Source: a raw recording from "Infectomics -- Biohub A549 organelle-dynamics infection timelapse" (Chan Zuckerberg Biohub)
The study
A collection of live 3D timelapses of A549 human lung adenocarcinoma cells carrying fluorescent reporters, filmed on the Mantis label-free and light-sheet microscope. With this marker, 81 fields were filmed per condition: uninfected (B2), dengue virus at MOI 5 (B3) and Zika virus at MOI 5 (B4).

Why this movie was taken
It is one field of the uninfected control, with no virus or vehicle added, for comparison with the infected wells. It was not chosen for what it shows and may be uneventful. Left: fluorescence, green = CAAX-mScarlet (plasma membrane), magenta = H2B-IFP (nucleus). Right: label-free phase of the same field, one plane. Scale 0.260 µm per pixel. 11 frames, 120 min apart, from 5 h to 25 h after the other wells were infected (taking the archive's hours post perturbation as the first frame). Fluorescence is a projection that may not span the whole cell depth, shown with gamma 0.7 and fixed contrast; the brightest parts can saturate. Bleaching, drift and focus are uncorrected. No channel reports infection. Fields of one well can overlap, so they are not independent replicates.

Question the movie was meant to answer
How do the shape, membrane, nuclei, number and arrangement of uninfected cells behave over these 20 h, as a baseline for the infected wells?

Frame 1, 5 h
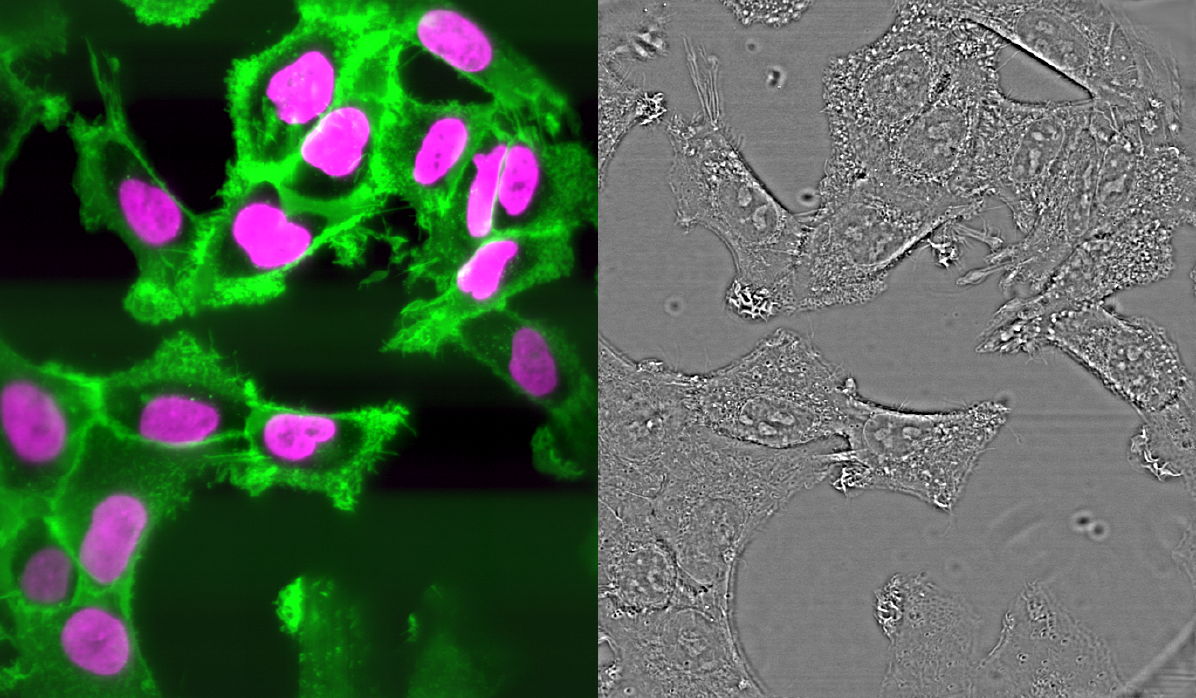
These A549 cells, an epithelial line from a human lung adenocarcinoma, are growing as loose islands on open substrate, still partly migratory and far from a closed sheet. CAAX-mScarlet, anchored by a lipid tail to the inner face of the plasma membrane, outlines junctions, ruffles and fine protrusions; H2B-IFP sits on chromatin and would reveal condensation, division or nuclear breakup. With no virus added, the field asks how much movement, division and death these cells show on their own.

About sixteen nuclei are visible, and all look to be in interphase: H2B fills them without condensed chromosomes, and nucleoli appear as H2B-poor holes and as distinct bodies in phase. Several are indented or kidney-shaped, common in this aneuploid cancer line and not by itself a sign of damage. Cells in the upper island are crowded, with two nuclei pressed side by side, while the lower-left cells are spread flatter.

Edges facing open space are active, with bristling membrane and thick ruffle clumps seen in both channels. The cell at the upper left trails straight fibres, probably retraction fibres left as its rear withdrew. Smooth concave edges between anchored corners suggest actomyosin tension. No cell is visibly rounding, blebbing or fragmenting.

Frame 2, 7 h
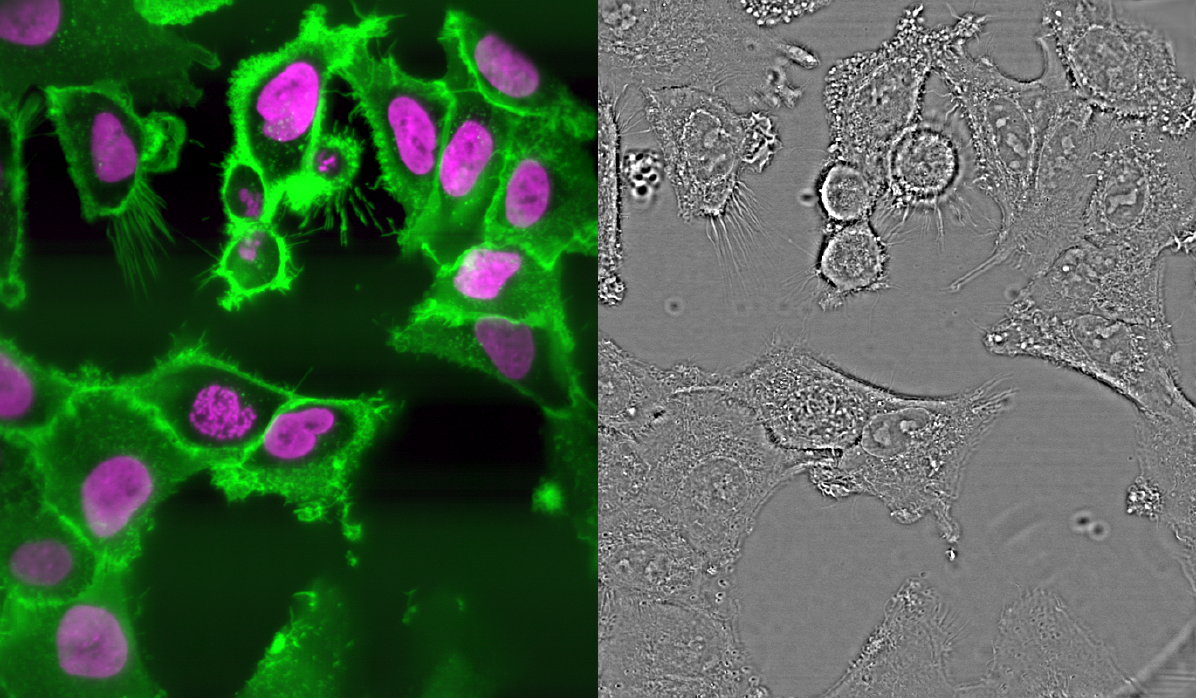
The population is cycling: several cells have entered or are leaving mitosis. In the lower island, one nucleus has gone from smooth to a ball of separate H2B-rich threads while its cell is still spread. This is prophase, with chromosomes condensing before full rounding.

In the upper island, three cells are now round and bright-rimmed in phase. The two touching ones each hold small, compact H2B masses and are probably sister cells finishing division, perhaps from the indented-nucleus cell there at 5 h, though two hours hides the split itself. The third, with compact chromatin and still tethered by fibres, is probably mitotic too. Tall rounded cells may extend beyond the projection, so its sparse H2B need not mean DNA loss; early death is less likely without blebbing but not excluded.

The upper-left cell has pulled away from the island and now trails fibres on its opposite side, suggesting it reversed direction. The squeezed nuclei on the right have spread apart, and another cell has moved in at the upper-left edge.

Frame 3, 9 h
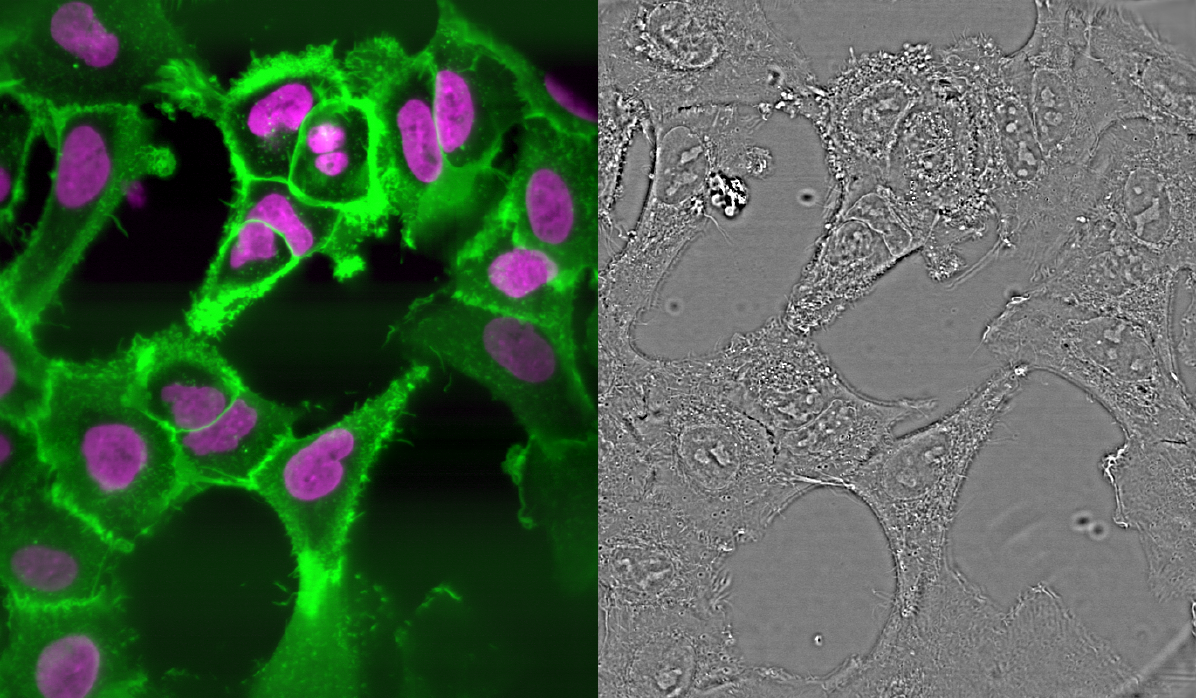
Mitosis has run to completion in the lower island. The prophase cell of 7 h is now two cells with decondensed nuclei on either side of a new curved CAAX-mScarlet junction, so condensation, segregation, cytokinesis and respreading all fit within two hours. The two round cells in the upper island have also flattened side by side, their nuclei enlarged and moulded against a shared junction, which supports their being sisters.

The third rounded cell has survived and respread, arguing against early death. It now holds two small, H2B-bright nuclei inside one membrane outline, with no membrane visible between them. Cytokinesis probably failed, leaving it binucleate, although a lobed nucleus after faulty mitotic exit or a cleavage membrane outside the projection could look similar.

Meanwhile migration is linking the islands. The upper-left cell has stretched down to the lower island, and the prophase cell's former neighbour has elongated into a bridge between cells, leaving rounded gaps with smooth, probably tensioned edges.

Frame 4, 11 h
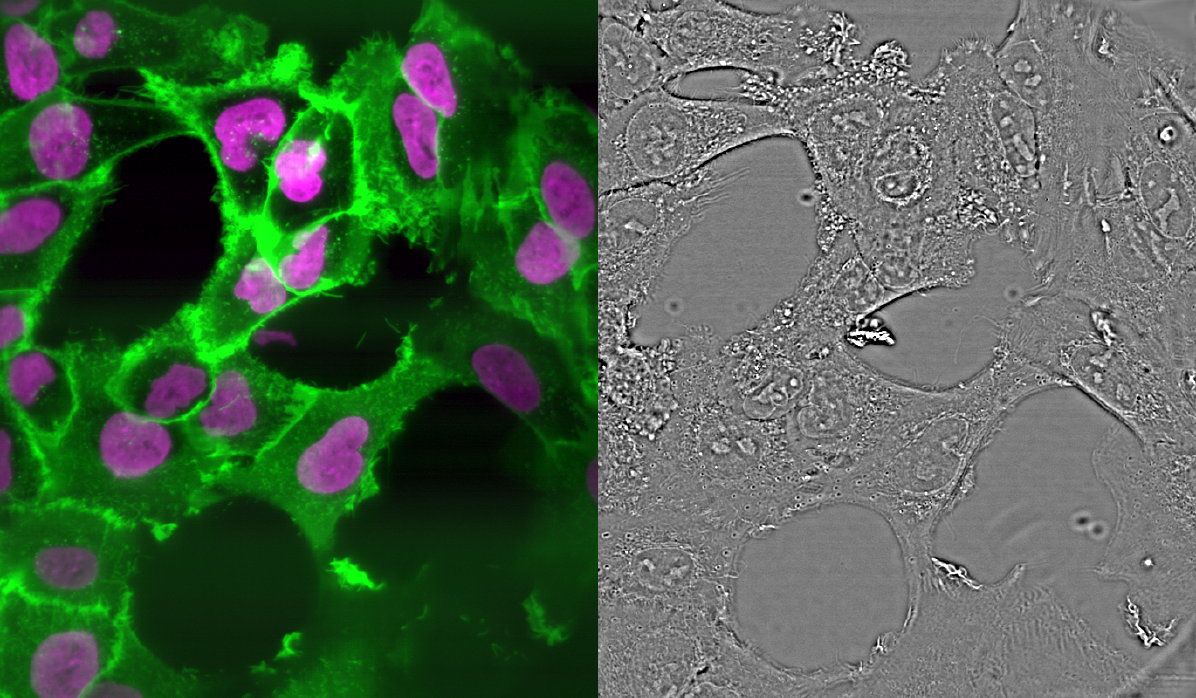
The separate islands are knitting into a network, mainly by migration and spreading. The lower sister from the upper island has reached the dividing island's daughter below, and their CAAX-mScarlet-rich edges now meet in a thick contact. Cells arriving from the left, one stretched to the upper island as a thin strip, have walled in the neighbouring gap. The bridge cell's tip has joined its right-hand neighbour, and the gap below, about 1,600 µm², is almost circular, as expected if contractile tension evens out its edge.

Both sister pairs remain in interphase. The cell that respread alone is now very probably binucleate. Its two H2B masses have enlarged until they abut, but phase shows a closed envelope round the smaller, with its own nucleoli, and no CAAX-mScarlet border divides them. Together they carry nearly twice the H2B signal of either upper-island sister, as expected if chromosomes separated without the cell dividing. Its neighbour's deep nuclear notch cradles CAAX puncta, probably endosomes or Golgi.

I see no new rounding or death. The refractile, H2B-channel-positive clump in the gap is probably older debris, similar to that seen near the upper-left cell at 9 h.

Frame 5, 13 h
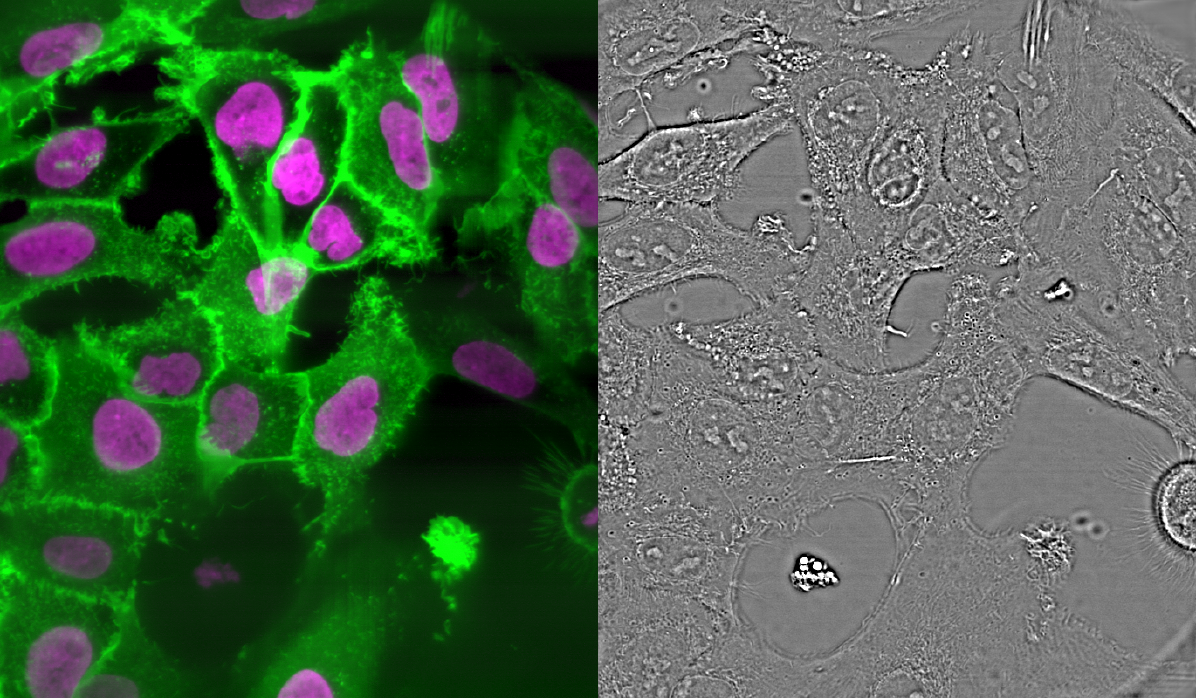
Spreading cells are closing the network's gaps, although remodelling runs in both directions. A cell from the left has pushed a rounded ruffle across the large left gap to the upper island's lower sister, splitting the space in two. Meanwhile the opening above that cell has widened. The lower sister has extended downward, its nucleus now well apart from its sibling's. In the lower island, the curved junction between the daughters has straightened and the right daughter has become polygonal, with sharp CAAX-mScarlet borders, as expected when maturing contacts balance cortical tension. The bridge cell has swung a ruffled front upward, narrowing the middle gap.

At the right edge, a previously flat cell has rounded up and left radial retraction fibres, which keep it tethered. This is probably mitotic entry, though its chromatin is mostly out of view and detachment before death remains possible.

The refractile, weakly H2B-positive clump in the circular gap was absent at 11 h; no cell died there, so it is probably debris that drifted or was carried in.

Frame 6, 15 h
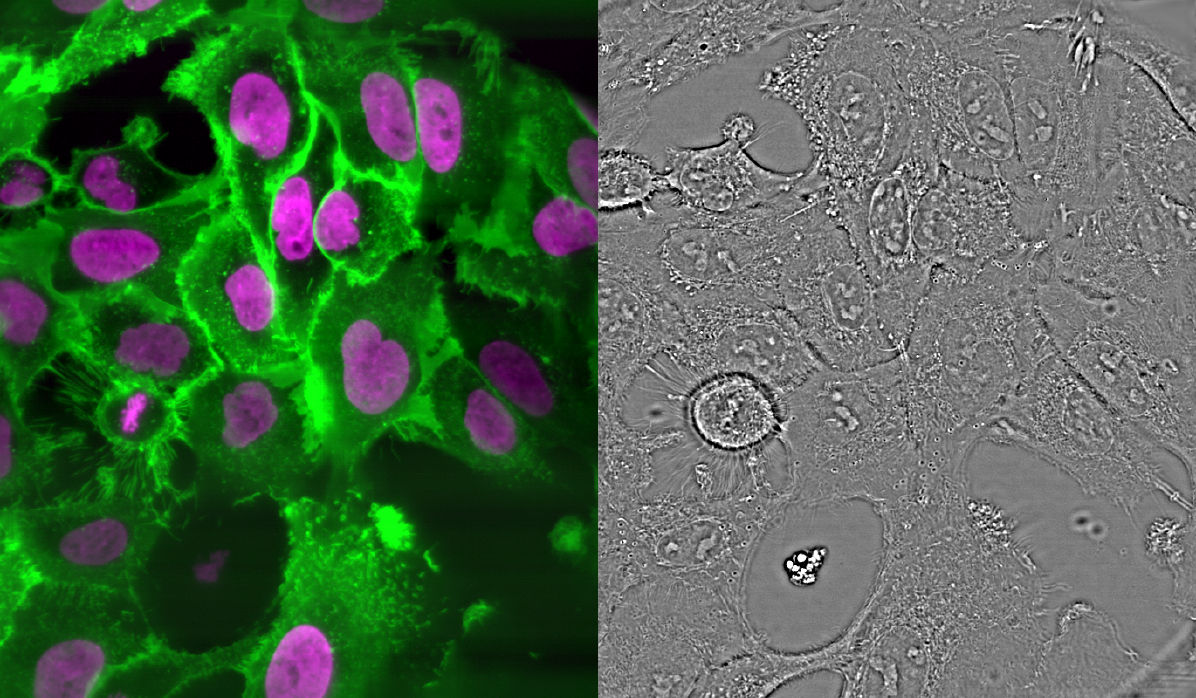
Another cell has entered mitosis, again in a crowded part of the sheet. The flat, large-nucleus cell at the left of the lower island has rounded up, and its condensed chromosomes form a ragged bar seen nearly edge-on, at or near metaphase. Dense CAAX-mScarlet-rich retraction fibres keep it anchored where it had been spread; in other cells such fibres help orient the spindle and guide respreading [PMC7614879].

A division probably also explains the two compact cells at the upper left. A thin knotted bridge still links them, and the fully visible nucleus holds about half the H2B signal of the single one there at 13 h. The flat neighbours right of the bridge cell are different: one nucleus has kept its 13 h size and the other carries more H2B signal, so the second is more likely an immigrant. It could have come from the rounded cell at the right edge, which is no longer visible there and whose outcome is unknown.

Around them, the bridge cell and the lower sister have sealed the middle gap with overlapping, membrane-rich edges. The bridge cell's nucleus looks broader, probably flattened by spreading. The large left gap has also closed, but the upper-left opening has widened as cells there contracted, and the debris-containing gap persists.

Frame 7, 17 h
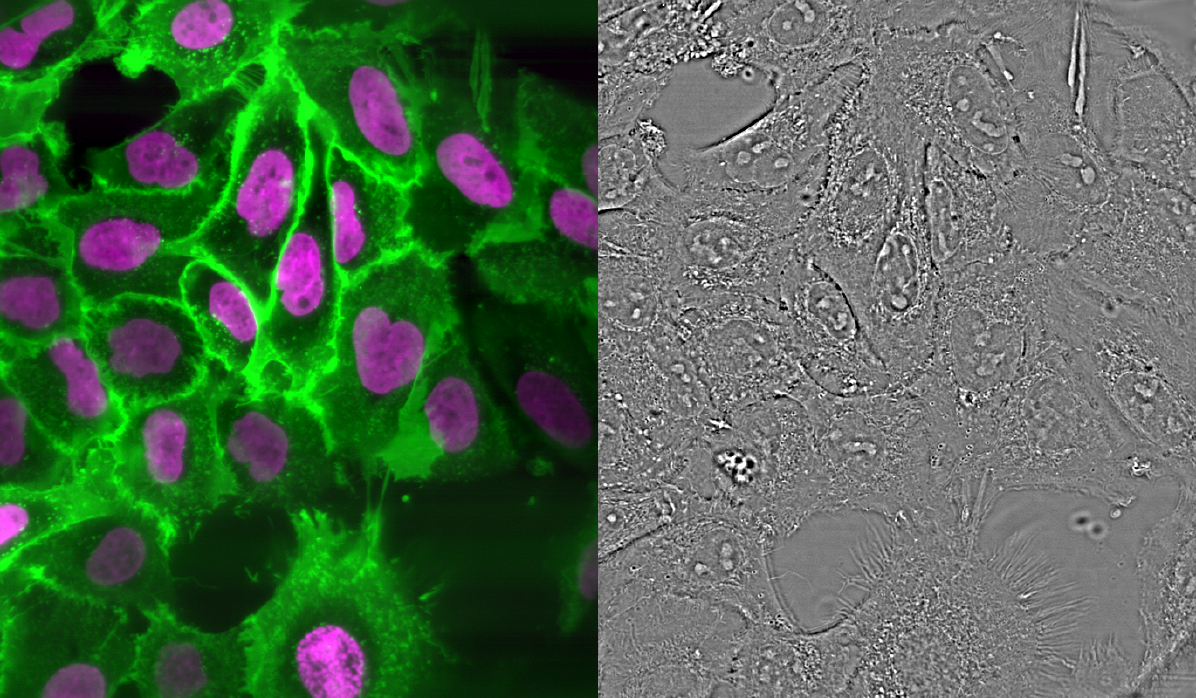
The metaphase cell has divided. Two smaller interphase nuclei now lie either side of where its plate stood, roughly along the axis perpendicular to it, as expected if the spindle set the division plane. Both daughters have respread over the ground its retraction fibres had held, and CAAX-mScarlet borders already join them to their neighbours, so anaphase to re-adhesion took under two hours.

Another cell is probably following. At the bottom, a nucleus that was smooth at 15 h now has coarse, H2B-bright clumps, suggesting early prophase. That cell is drawing in its margin and leaving radial retraction fibres, so adhesion seems to loosen as chromosomes condense.

The compact upper-left cells have flattened, narrowing the opening there, which fits post-mitotic respreading. Crowding persists centrally: cells have slid downward between taut junctions, one nucleus is squeezed into a narrow strip, and the cell below has contracted. The refractile clump has left the gap and now sits over the daughters, supporting debris. No cell is visibly dying.

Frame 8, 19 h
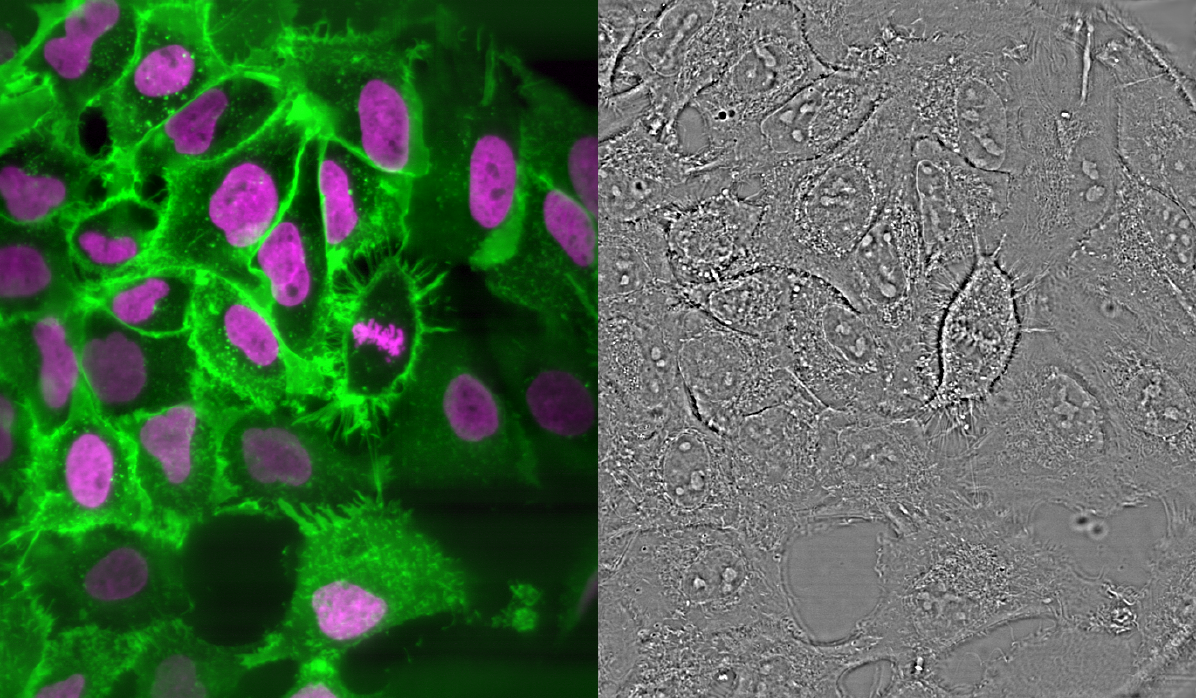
Another cell has entered mitosis. The central cell with the notched nucleus, probably the former bridge cell, has withdrawn its broad lamella and drawn into a spindle-shaped body moored by radial retraction fibres. Its chromosomes form a ragged plate across the short axis, with arms still projecting, so it is in late prometaphase or metaphase with the spindle probably along the long axis. An indented nucleus clearly did not prevent mitotic entry.

Left of centre, one oval nucleus appears to have become two smaller, bean-shaped ones, each with about half its H2B signal, in compact cells separated by CAAX-mScarlet-rich membrane. This is probably a division completed between frames.

The bottom cell has probably divided too. Its coarse, prophase-like nucleus has given way to a smaller one with nucleoli again visible in phase, facing a second at the field edge. The narrow neck between them carries a CAAX-mScarlet-rich knot and a refractile bar, as expected of the bridge left by cytokinesis. The second nucleus is mostly outside the field and segregation was not seen, so contact with a neighbour is not excluded.

Cells converging at the upper left have nearly closed that opening, while the smooth-edged lower gap persists. No cell is visibly dying.

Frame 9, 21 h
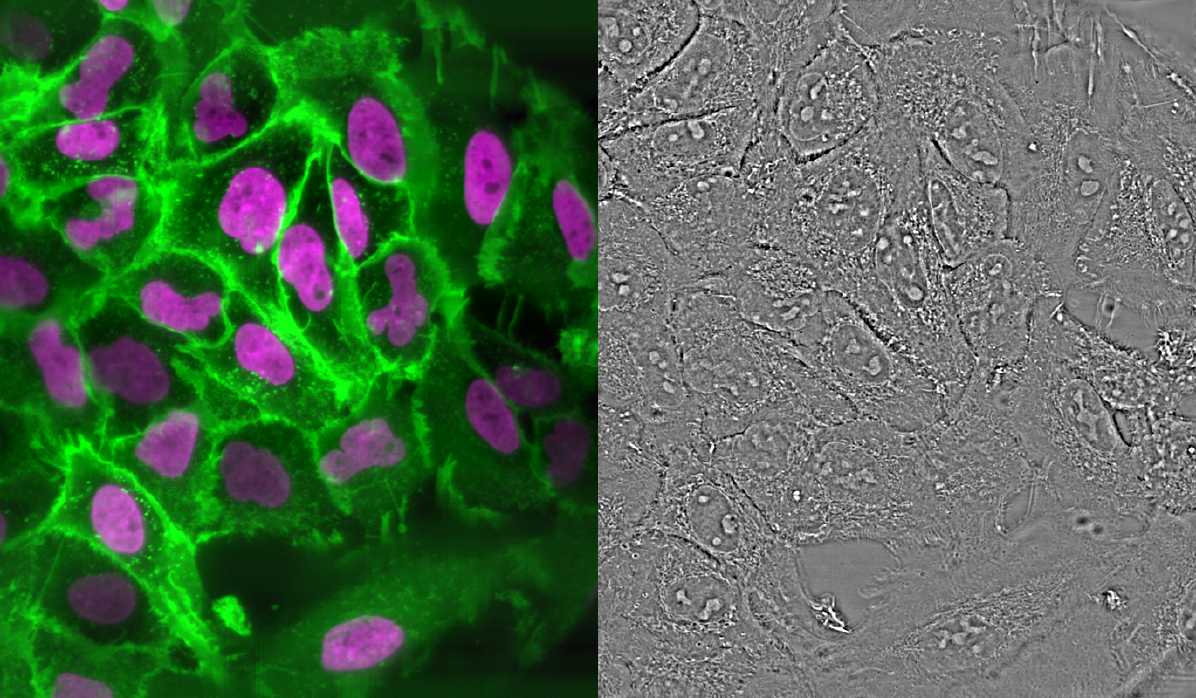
The central cell has completed division, confirming a productive spindle along its long axis. Two nuclei now lie above and below the former plate, each in a respread daughter with ruffled edges in place of the retraction fibres. Both nuclei are strikingly lobed, though H2B is decondensed and nucleoli are visible in phase. These are probably young G1 nuclei whose envelopes closed around unevenly gathered chromosomes; the ragged plate would fit this, but segregation was not seen. The suspected sisters left of centre have flattened, and their nuclei are now bent and lobed too.

On the right, two smaller, dim nuclei in compact, granular cells lie where one large, dim nucleus was, so a division is likely there, though immigration would look similar.

The bottom cell, probably a new daughter, has elongated and its nucleus has smoothed. It holds at most about 70% of the H2B signal seen in its precursor at 17 h, which fits chromatin shared at mitosis. The upper-left opening has sealed. The lower gap has kept about the same area, near 600 µm², but turned from a rounded hole into a wedge as a left-hand cell advanced along its side. Withdrawing lamellae have exposed substrate at the right. No cell is visibly dying.

